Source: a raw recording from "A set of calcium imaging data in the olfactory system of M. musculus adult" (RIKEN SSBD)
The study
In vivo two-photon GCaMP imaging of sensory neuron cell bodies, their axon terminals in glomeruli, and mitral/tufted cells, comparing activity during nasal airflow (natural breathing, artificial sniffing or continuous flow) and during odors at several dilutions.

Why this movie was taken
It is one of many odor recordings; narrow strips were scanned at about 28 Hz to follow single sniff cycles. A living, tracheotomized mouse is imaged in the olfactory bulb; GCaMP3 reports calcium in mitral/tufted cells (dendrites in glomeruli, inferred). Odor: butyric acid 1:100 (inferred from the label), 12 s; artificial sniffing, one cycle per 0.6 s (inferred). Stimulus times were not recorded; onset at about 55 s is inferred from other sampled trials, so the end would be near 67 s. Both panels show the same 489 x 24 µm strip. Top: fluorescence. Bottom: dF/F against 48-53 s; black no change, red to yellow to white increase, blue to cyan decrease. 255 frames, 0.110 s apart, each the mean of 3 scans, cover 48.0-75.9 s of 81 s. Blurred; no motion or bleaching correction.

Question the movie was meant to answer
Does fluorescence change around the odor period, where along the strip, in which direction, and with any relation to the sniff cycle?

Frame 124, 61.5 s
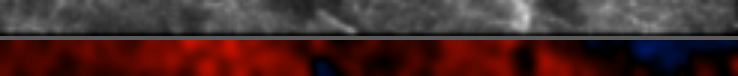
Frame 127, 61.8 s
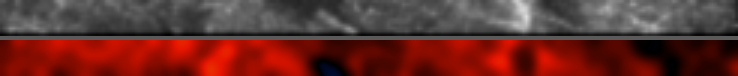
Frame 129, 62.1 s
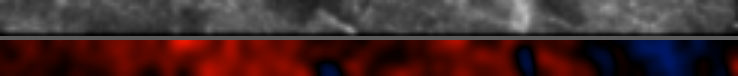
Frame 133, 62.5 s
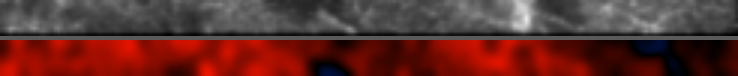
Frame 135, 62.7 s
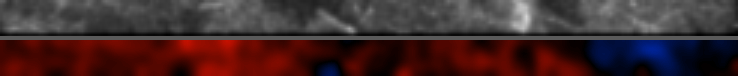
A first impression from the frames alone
Late in odor the patch sits near baseline yet collapses at offset, so odor drive may be replacing a lost airflow drive. From about 60 s this patch averages near baseline with a full sniff swing, which looks like a response that has adapted away. At 67.6-68.0 s, near the inferred odor end, it falls quickly well below baseline and its swing almost disappears. If odor no longer affected it, removing odor should have changed little. One reading is that the airflow-driven floor fell during odor but was hidden, because odor-bearing inhalations supplied both the remaining level and the swing. Near-baseline fluorescence would then be a sum of excitation and a lowered floor. Rebound inhibition triggered by odor offset is the main alternative. The fall and its timing are seen; the hidden floor is inference.

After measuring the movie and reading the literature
Smell ends, and sniff-driven bulb activity drops out
In all four recordings of one strip of mouse smell-relay tissue, when a 12-second smell ended the calcium signal fell well below its starting level and its rise with each sniff mostly vanished for several seconds, but the recordings do not show why.

First, what is missing: the claim that odor hides a lowered airflow floor needs clean sniffs interleaved in the odor, odors of several lengths, or sensory-axon imaging. None was available, so it is untested.

The event itself is real. In the patch beyond the bright putative soma, butyric acid raises fluorescence by about 60%. By 60-67 s the mean is within a few percent of pre-odor level and the sniff-locked swing (7.6%) matches the pre-odor swing (7.9%). At about 67.3 s the signal falls with a time constant of 0.44 s to 32% below baseline, and the swing drops to 1.7%. This repeats in 4 of 4 trials, with undershoots of 27-34%. Across all trials 244 of 244 bins go below baseline and 243 of 244 lose swing, so the event is strip-wide, and the soma falls most. Motion, saturation, gamma, offset and frame averaging do not explain it. Sniffing evidently continues, because the far left still follows the rhythm.

What kind of fall is it? If inhibition in proportion to odor excitation caused it, the most odor-excited places should fall furthest. In 3 of 4 trials they do not: undershoot follows the swing seen in clean air before odor (r 0.80-0.84) far better than the odor peak (r -0.05 to 0.35). In the fourth the two are close (0.63 and 0.54). The contrast leans partly on one region with large odor responses and small swing; without it the fourth trial reverses (0.52 against 0.56). In absolute fluorescence the odor peak does nearly as well in two trials and better in one. Odor peak also adds something of its own. Joint recovery of level and swing, which I first counted as support, is no better than a shared rise with time. I therefore favour lost airflow-driven activity as the main component, at about 60%.

Whether the floor had already fallen during odor cannot be told. Models with a fallen and an intact floor fit about equally well, and phase does not separate them.

The site is open too: sensory-neuron adaptation, inhibition within the bulb, and reduced nasal airflow all predict loss of level and swing together.

Post-odor suppression in mitral/tufted dendrites is published (PMC13066794), and airflow-driven bulb activity is known. Left as new, for one strip, one animal and one odor, is the loss of sniff swing with the level and its link to airflow responsiveness. The probable source paper, Iwata et al. 2017, could not be read and may plot these traces.

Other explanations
These sites of action can each produce the loss, and none is excluded.

Sensory-neuron adaptation carried over to airflow and spontaneous firing, about 40%. For: joint loss of level and swing with slow recovery. Against: retained swing fraction is not lower where odor response per airflow response was larger (r 0.24, 0.39, 0.23, -0.03). No axon imaging of this field.

Offset-triggered or lingering inhibition within the bulb (granule, periglomerular or feedback), about 35%. For: post-odor suppression of previously excited mitral/tufted glomeruli is published, with those authors favouring circuit mechanisms; odor peak adds to undershoot here; shunting or presynaptic inhibition would also fall hardest on actively driven places. Against: in 3 of 4 trials undershoot follows odor-response size poorly.

Less nasal airflow after odor (valve, pressure, or irritation and swelling by the acid), about 20%. For: predicts undershoot in proportion to airflow swing, and 243 of 244 bins lose swing. Against: retained swing differs by place (far left about 50%, patch about 25%, x=200-300 about a third in main), though thresholds could produce that. No flow trace exists.

Bleaching, drift or defocus, under 5%. Against: timing near the inferred offset and partial recovery in 4 of 4, shift 1 px or less, unequal falls by structure.

Indicator undershoot or simple GCaMP decay, under 5%. Decay alone cannot carry fluorescence below baseline for 8 s with swing lost (inference).

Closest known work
Nearest: PMC13066794 (opened, selected passages): awake Thy1-GCaMP6f mice, mitral/tufted glomerular dendrites, 5 s odors. OFF activity is anticorrelated with ON activity and outlasts the odor. Same: dendrites excited by odor are suppressed after it. Differs: awake natural breathing, no sniff-resolved swing and no airflow map in the passages read. Left as new: loss of the sniff swing together with the level, and an undershoot that follows pre-odor swing better than odor peak in 3 of 4 trials.
PMC8059884 (opened, passages): suppressive mitral/tufted calcium responses usually accompany reduced glutamate. Same: suppression as lost drive. Differs: scored up to 0.5 s after offset, no airflow baseline.
PMC13116878 (opened, passages): basal glomerular activity partly driven by airflow, lowered by nostril plugging. Differs: no post-odor collapse in passages read.
PMC3027679 (opened, passages): airflow alone gives rat mitral/tufted cells respiration-related firing. Differs: nothing on post-odor loss in passages read.
PMC4585128 (opened, passages): glomerular habituation after 30 s odor, attributed in title and abstract to reduced sensory input. Differs: tests odor responses, not airflow.
PMC5719977 (opened, passages): mitral cells adapt to continuous odor background.
PMC8578712 (opened, passages): receptor blockade lessens adaptation across sniffs.
PMC12506969 (opened, passages): airflow processing and bulb inhibition.
PMC3610170 (opened, passages): apparent offset responses can arise from sniff bursts; here sniffing is artificial (inferred).
PMC5179112 (opened) and PMC4219419 (opened, no matching passage): nothing nearer.

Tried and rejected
Stopped sniffing after odor: rejected, the 1.67 Hz swing persists at far left.
Drift, defocus, spliced frames, saturation, display gamma, dark offset: not supported.
Undershoot as an inverted copy of the odor response: weak spatial match in 3 of 4 trials, moderate in the fourth.
Joint recovery of level and swing as evidence for returning airflow drive: withdrawn as a discriminating test, both simply rise with time.
Phase change as a sign that odor replaced airflow: late minus pre phase of the patch is -2, -10, +10, +8 deg (1 deg is about 1.7 ms), inconsistent in sign.
Late-swing map to separate hidden from intact floor: indecisive. Late swing also correlates with the airflow map (r 0.53-0.76), which an intact floor predicts, but the hidden model reproduces it.
First registration script failed, rerun; output for the fourth movie, cut off in checks, was completed in a check.

